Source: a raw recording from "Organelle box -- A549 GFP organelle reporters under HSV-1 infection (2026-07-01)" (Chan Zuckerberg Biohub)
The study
Live A549 human lung adenocarcinoma cells, each well carrying one GFP-tagged organelle marker, are left uninfected or given mCherry-tagged herpes simplex virus 1 (HSV-1) at MOI 3 and imaged on a spinning-disk confocal.

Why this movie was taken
It is one of 16 infected fields with this marker, all from well B3; 9 uninfected fields come from well A3. The collection pairs organelle reporters with infection; this field was not chosen for what it shows. Top left: GFP-tagged SLC3A2, a plasma membrane marker (maximum projection, which may not span the cells' whole depth). Top right: label-free phase reconstructed from brightfield, one plane. Bottom left: the virus's mCherry, which fills infected cells, one plane. Bottom right: Hoechst (DNA), one plane. Seven frames, at 0, 3, 6, 9, 12, 15 and 18 h after virus was added; 0.351 µm per pixel. Cells can move, divide or detach unseen between frames. Fluorescence is shown at fixed contrast with gamma 0.7, and the brightest parts can saturate. Bleaching, drift and focus are uncorrected. Fields of one well may overlap and are not independent replicates.

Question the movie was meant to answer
What, if anything, changes in the membrane marker, cell shape, virus signal and nuclei over 18 h after virus is added, and how does this compare with uninfected cells?

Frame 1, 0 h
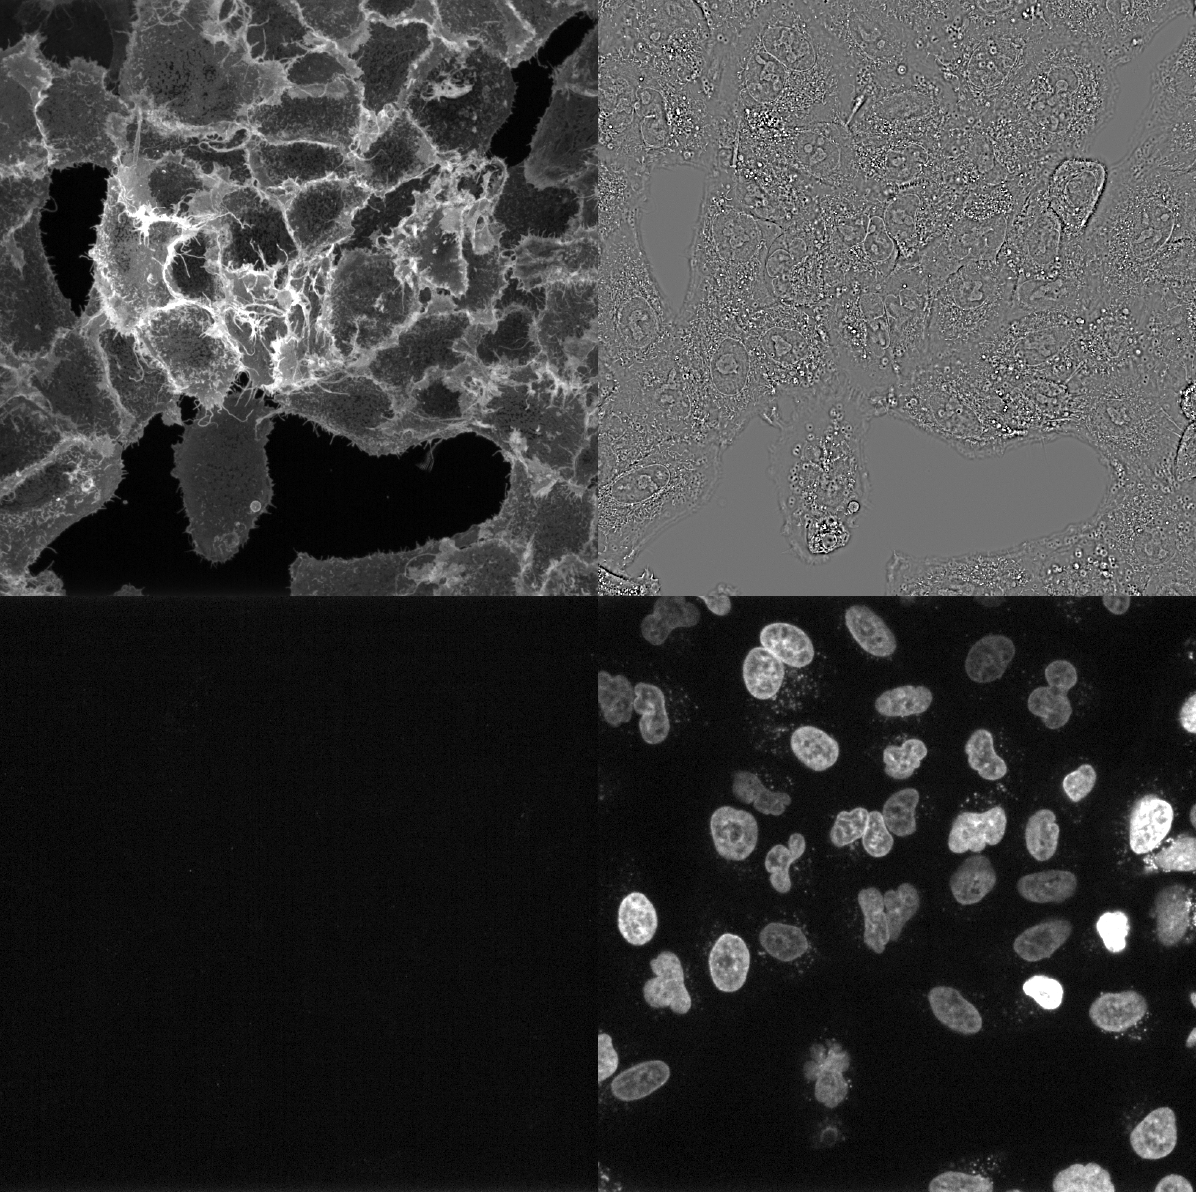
These A549 cells form a nearly confluent epithelial sheet, and the marker, SLC3A2 (CD98 heavy chain), is a surface glycoprotein known to escort amino acid transporters such as LAT1 to the plasma membrane and to bind integrins. It therefore reports how much membrane the cells hold at their contacts, free edges and protrusions. The experiment asks how HSV-1 alters this. From other work, the virus fuses with the cell, sends its capsid to the nucleus, takes over transcription there and remodels the chromatin, cytoskeleton and membranes. The mCherry has to be made in the host cell, so it reports viral gene expression rather than entry.

At 0 h that expression has not begun: mCherry is at background. SLC3A2 outlines flat, polygonal cells, strongest along contacts and in fine spikes and fibres, especially in a central cluster where cells probably overlap or express more reporter. Cells at the gaps are well spread. Most nuclei are oval with textured chromatin and phase-visible nucleoli, as in interphase. Several are lobed, two are small and intensely Hoechst-bright, perhaps dying, and the cell reaching into the lower gap has a strongly lobed nucleus. These irregularities predate any viral signal, so they belong to the baseline and should not later be credited to infection.

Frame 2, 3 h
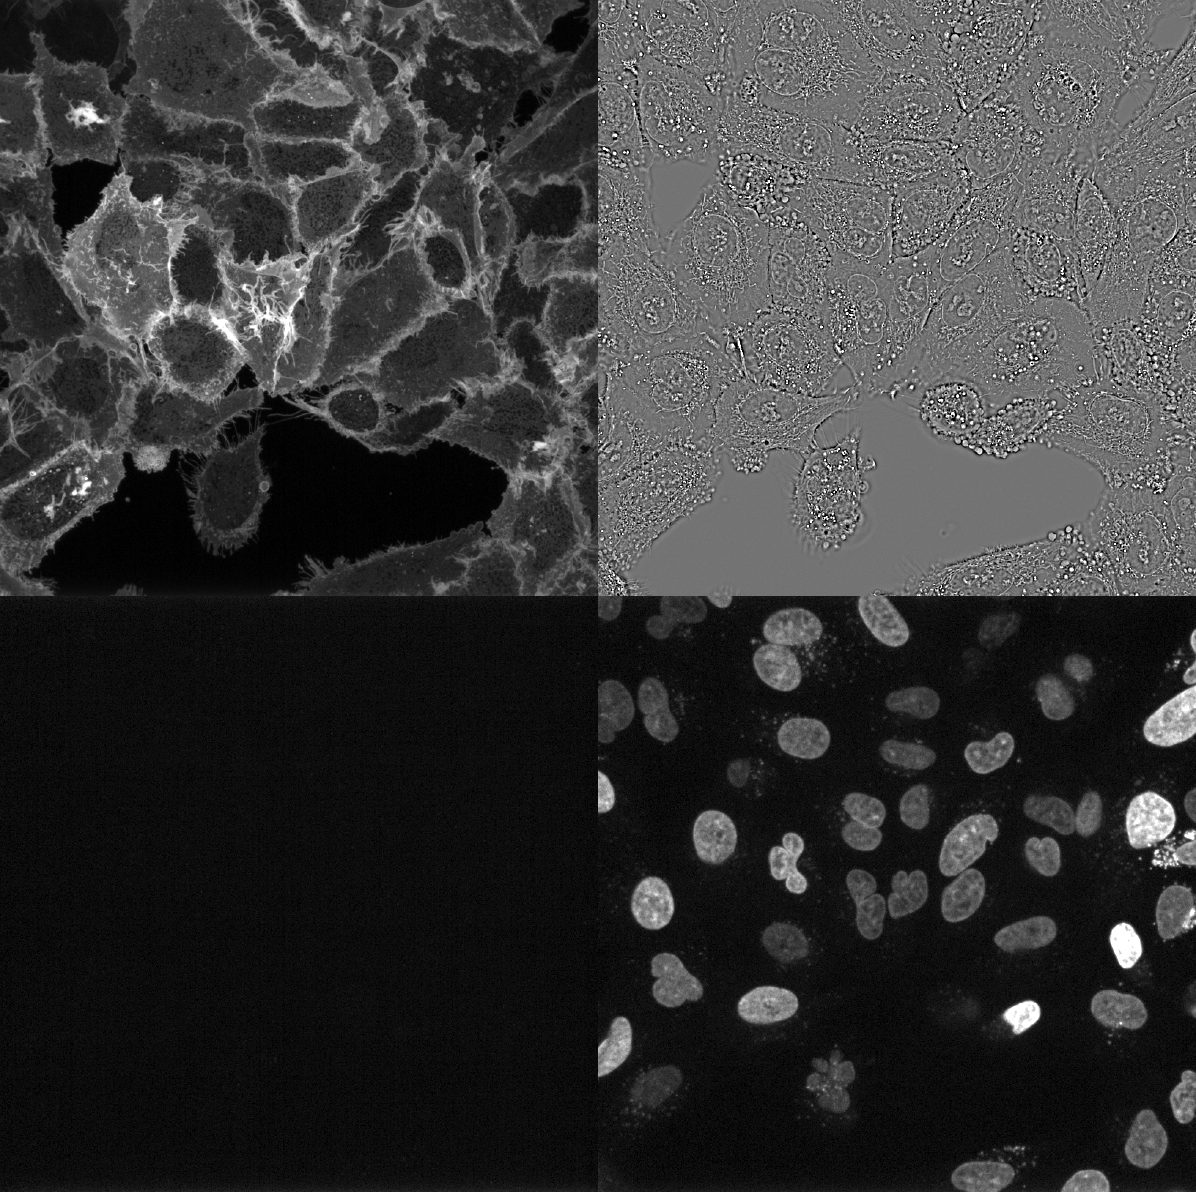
No cell yet makes detectable viral mCherry, although by 3 h HSV-1 usually has genomes in the nucleus and immediate-early genes active. Infection may be under way below what this reporter shows.

The sheet is remodelling: cells shift against their neighbours and the left gap narrows, as gaps also do in uninfected fields. Other changes differ from those fields. The cell in the lower gap has narrowed and lost over a third of its summed SLC3A2, leaving fine SLC3A2-positive fibres at its margin, probably retraction fibres. At that gap's upper edge a flat cell has rounded into a granular body ringed by SLC3A2, and its nucleus has faded to a blur, probably lifted out of the plane. Early infection, a reaction to the inoculum or mitotic entry could each explain this.

SLC3A2 is weaker at many contacts and in the central cluster, while a few cells carry bright patches over their bodies, perhaps ruffles or internalised membrane. Nuclei look dimmer and smoother: mean nuclear Hoechst falls by over a third here and by about 30% in two sister infected fields, but by at most 18% in three uninfected ones. Bleaching therefore does not readily explain it; focus or an early nuclear response may. The two intensely bright nuclei keep some texture, and the cells around them have become granular and knobbly, so dying remains possible.

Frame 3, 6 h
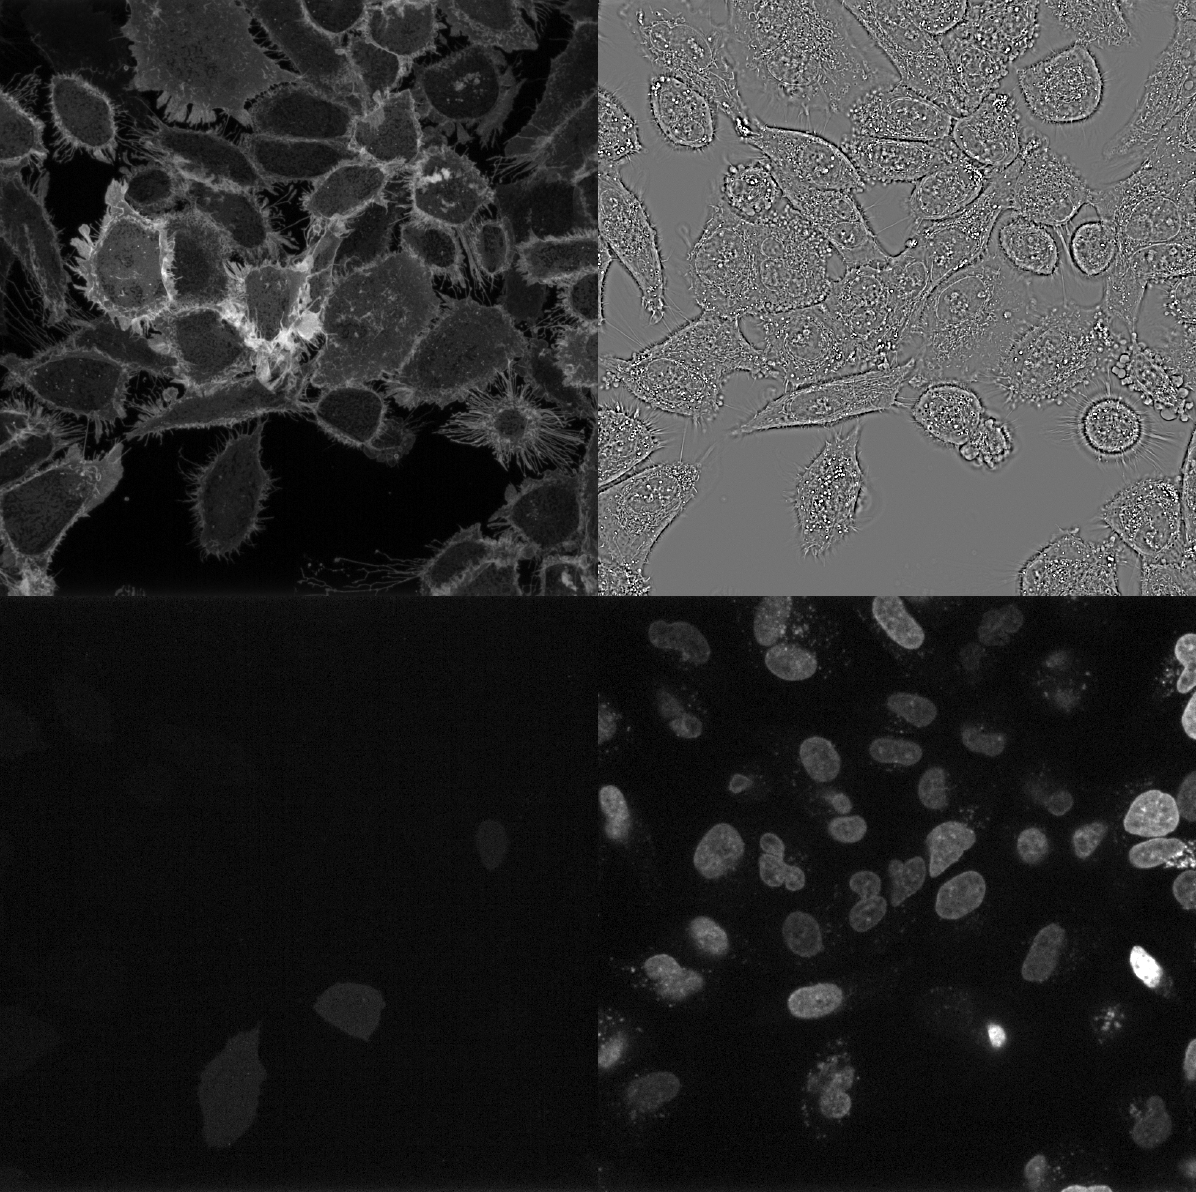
Viral gene expression has become visible: faint mCherry now fills the cell in the lower gap, the rounded cell at that gap's upper edge and a small compact cell toward the right, with weaker traces in a few others. The first two had narrowed or rounded by 3 h, before any signal, which favours early infection as the cause, though the lower cell's lobed nucleus predates it.

The sheet is coming apart. Cells contract, gaps open along former contacts, and SLC3A2-rich retraction fibres fringe most margins, including long beaded strands left by a withdrawn cell at the bottom. One cell has rounded onto a halo of fibres, and only Hoechst puncta remain in plane. Many retracting cells lack clear mCherry, yet two sister infected fields contract over the same interval, while in three uninfected fields cells are spreading and closing gaps. Culture or imaging stress alone is therefore unlikely. Infection still below the reporter's threshold is probable, although a response to the inoculum or to signals from neighbours is possible. SLC3A2 per unit of cell area has fallen to about half its starting level, and nuclear Hoechst to less than half; neither falls comparably in the uninfected fields, so bleaching is a poor explanation.

The two intensely Hoechst-bright nuclei now sit in blebbing bodies, and one has shrunk to about a third of its starting area, so they probably are dying. Their brightness predates viral signal.

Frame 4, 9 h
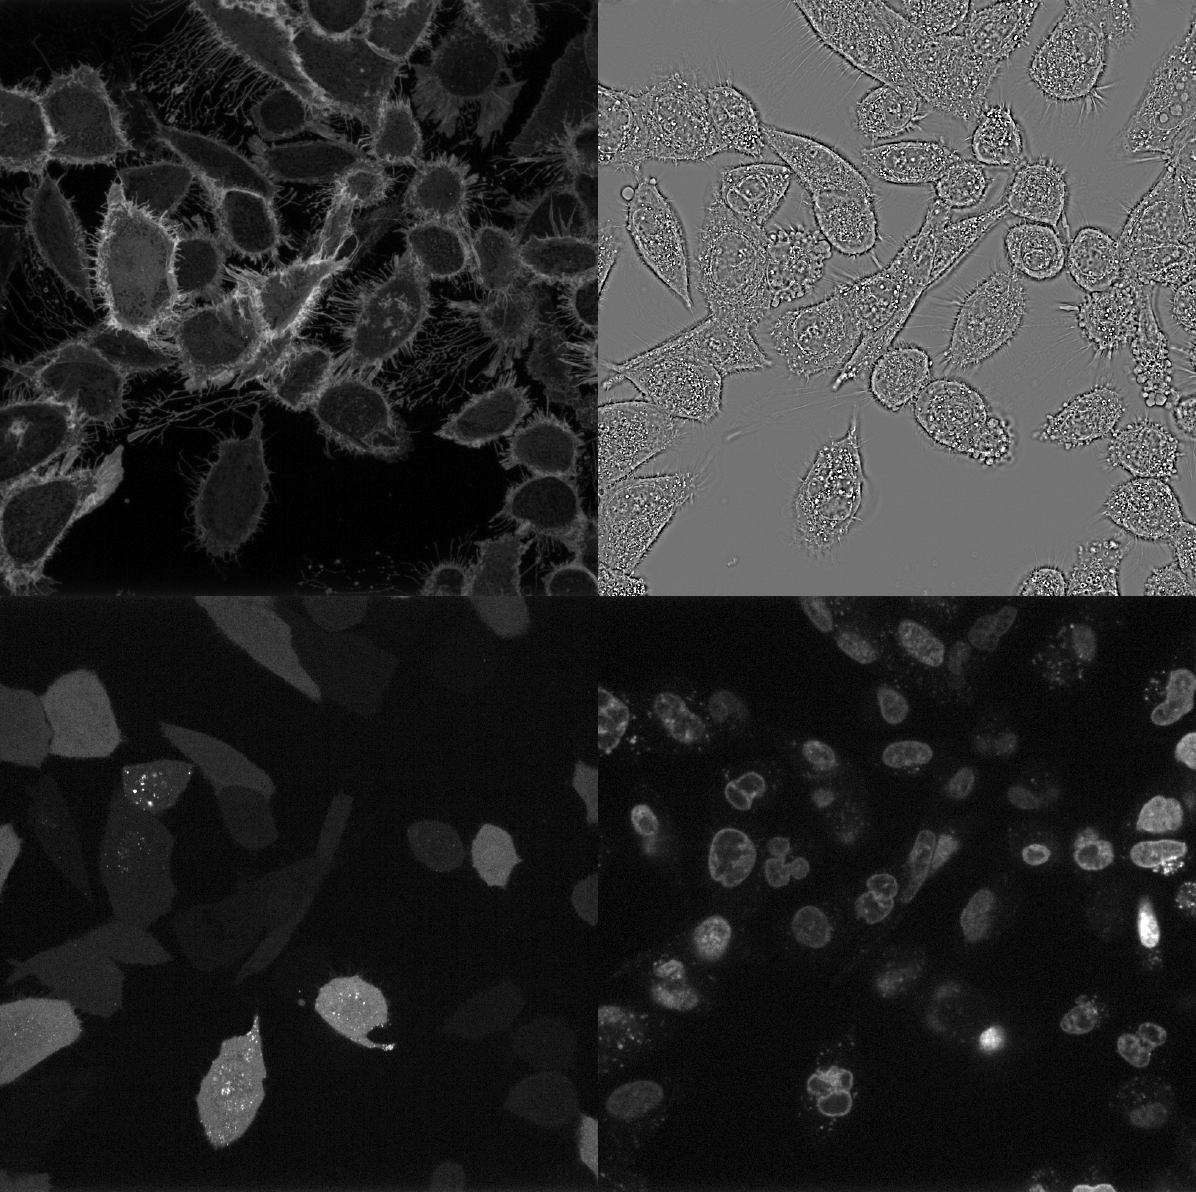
Viral gene expression has spread to most of the sheet, at widely differing levels: the two cells that lit first are among the brightest, and many neighbours now carry faint to moderate mCherry. In other HSV-1 cultures, onset also varies between cells by more than 3 h (PMC5671993). Several cells had been contracting without clear signal at 6 h, which strengthens sub-threshold infection as an explanation. A flat central cell has shrunk to a fibre-fringed spindle, and another cell blebs, both without clear mCherry. Uninfected fields at this age keep spreading, so these are probably responses to the infected culture too, whether from unseen infection or from neighbours.

Some nuclei are reorganising. In the lower-gap cell and an upper-left cell, Hoechst now lines the rim of dim interiors, which fits viral replication compartments pushing host chromatin outward, as they do in other HSV-1-infected cells (PMC6832731). The former's lobing is still baseline. mCherry puncta in several cells could be aggregates or lysosomal, since mCherry survives acid.

SLC3A2 stays at the cell surface while withdrawing cells strand beaded fibres on the substrate, so membrane is being left behind as cells contract, but the marker also keeps dimming within cells. The cell that had rounded onto a halo of fibres has probably respread, with faint mCherry. One early-lit cell curves an arm around the dying blebbed body, perhaps beginning to engulf it.

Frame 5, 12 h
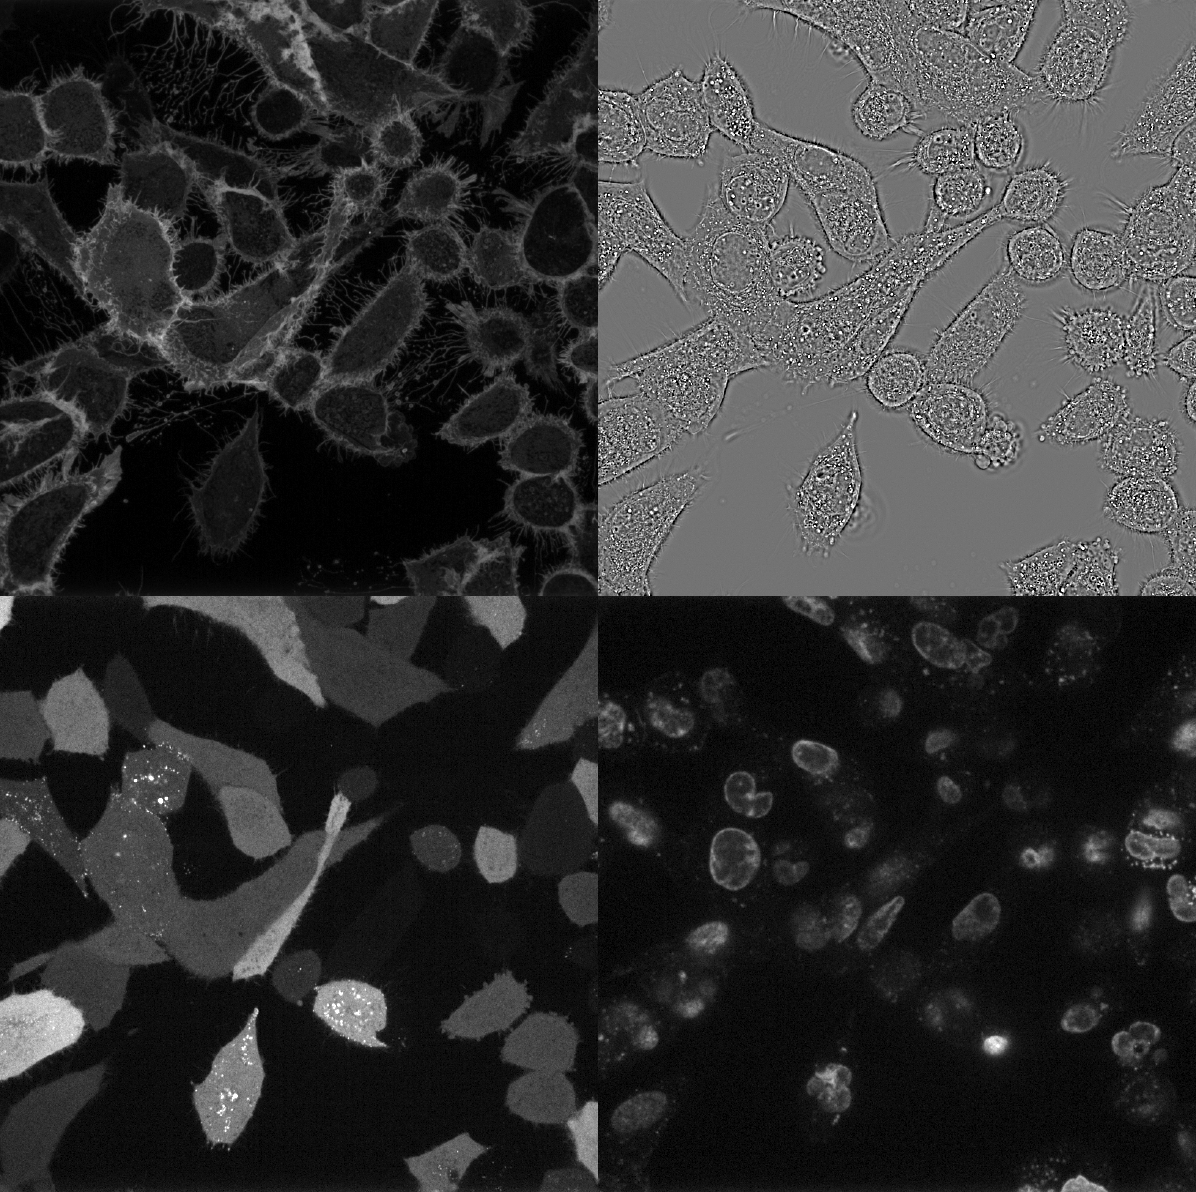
Viral gene expression is accelerating: mCherry has risen in most infected cells, jumping from faint to bright in the narrow central cell and becoming clear in the lower-right cluster. Most neighbours keep sharply different levels, which argues against widespread cell fusion.

More nuclei now look emptied at the centre. The large left-central nucleus, patchy at 9 h, has a smooth Hoechst rim, as do others above it, consistent with expanding replication compartments. Nuclei of uninfected fields keep their even texture.

Shape does not simply follow the amount of mCherry. Several mCherry-positive cells have broadened, including the left spindle, while compact round cells near the centre and the fibre-fringed spindle remain dark or very faint. Since uninfected cells at this age are spread and nearly all in contact, these dark compact cells probably are responding to infection around or within them rather than to culture age. SLC3A2 still marks margins and stranded fibres. mCherry puncta now also line some contacts, perhaps as vesicles or viral material.

The early-lit cell's arm has shortened to a stub, leaving the dying body outside, so my engulfment suggestion is not supported. The other dying body, toward the right, has dwindled and its nucleus has faded, by loss of DNA or by leaving the plane.

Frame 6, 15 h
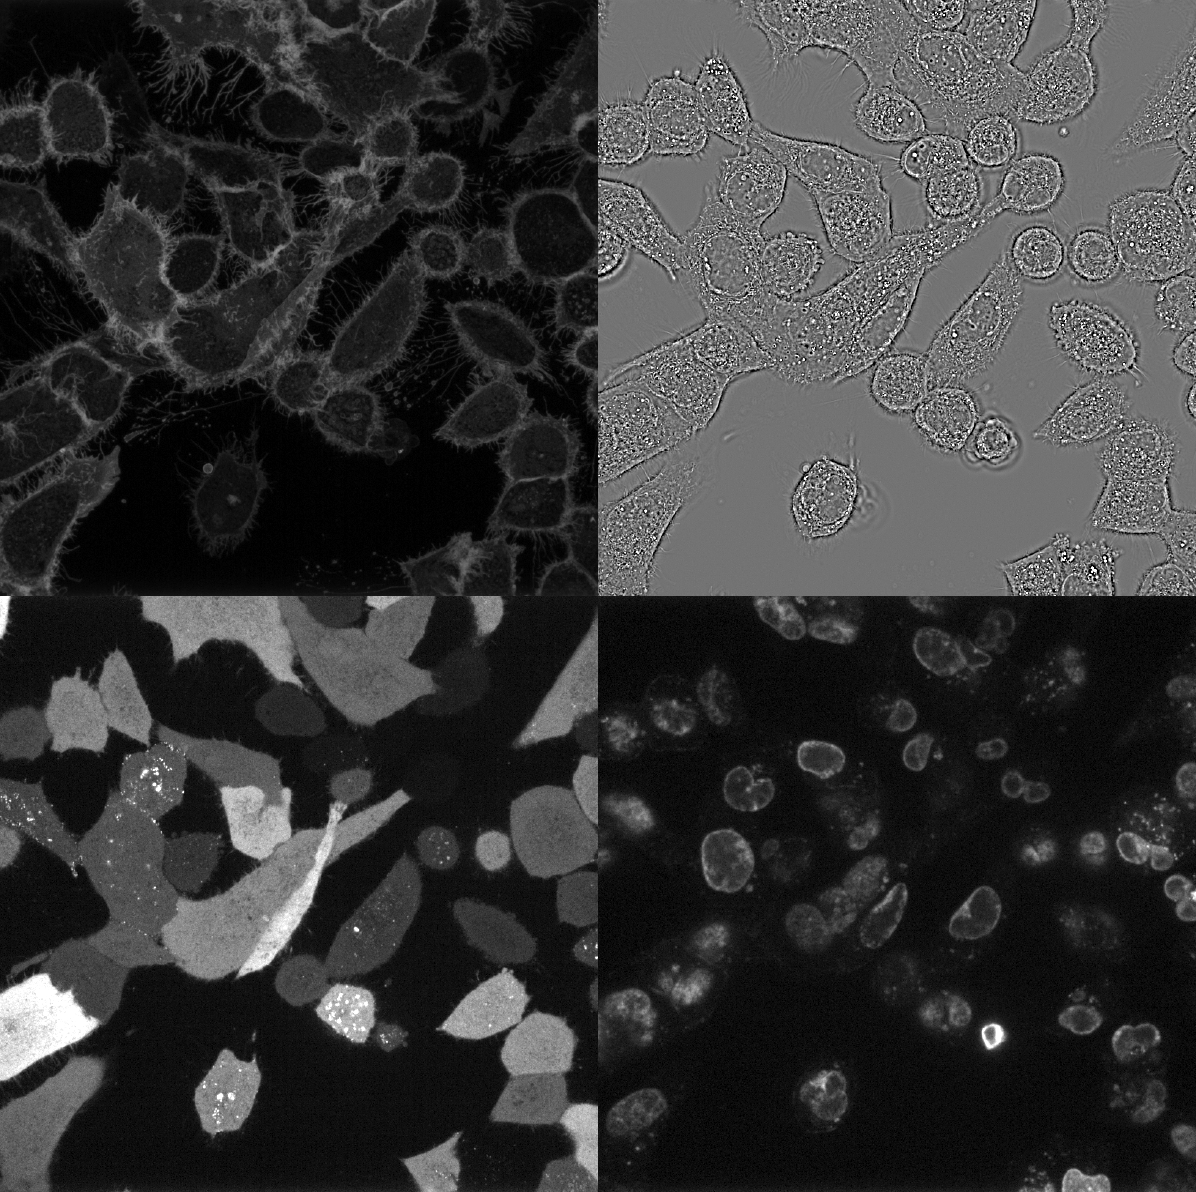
Late-starting cells are catching up, and viral gene expression now reaches nearly every cell. The fibre-fringed spindle and several compact cells near the centre, dark or very faint at 12 h, now carry faint to moderate mCherry. This favours delayed infection for cells that contracted before any signal. The spindle's nucleus has lost its texture to a Hoechst rim, consistent with replication compartments expanding as expression rises.

The two earliest-lit cells no longer gain summed mCherry in the plane. Both have become more compact, which concentrates the signal in the rounded one, and the lower one has withdrawn its tail. They may have passed their peak of expression, but one plane cannot prove it.

The two dying bodies now differ. The one toward the right has gone from every channel, so it has probably detached. The one beside the early-lit cell has largely rounded up, and its nucleus has hollowed into a bright Hoechst ring rather than condensing further. mCherry puncta and a faint diffuse signal mark this body, from material shed by its neighbour or from late detection of its own infection.

SLC3A2 still outlines intact margins and stranded fibres but keeps weakening, unlike in uninfected fields, where it holds or rises under the same schedule; bleaching alone is an unlikely cause. In the lower-gap cell a patch of SLC3A2 now stands out over the dim cell body, perhaps internalised membrane.

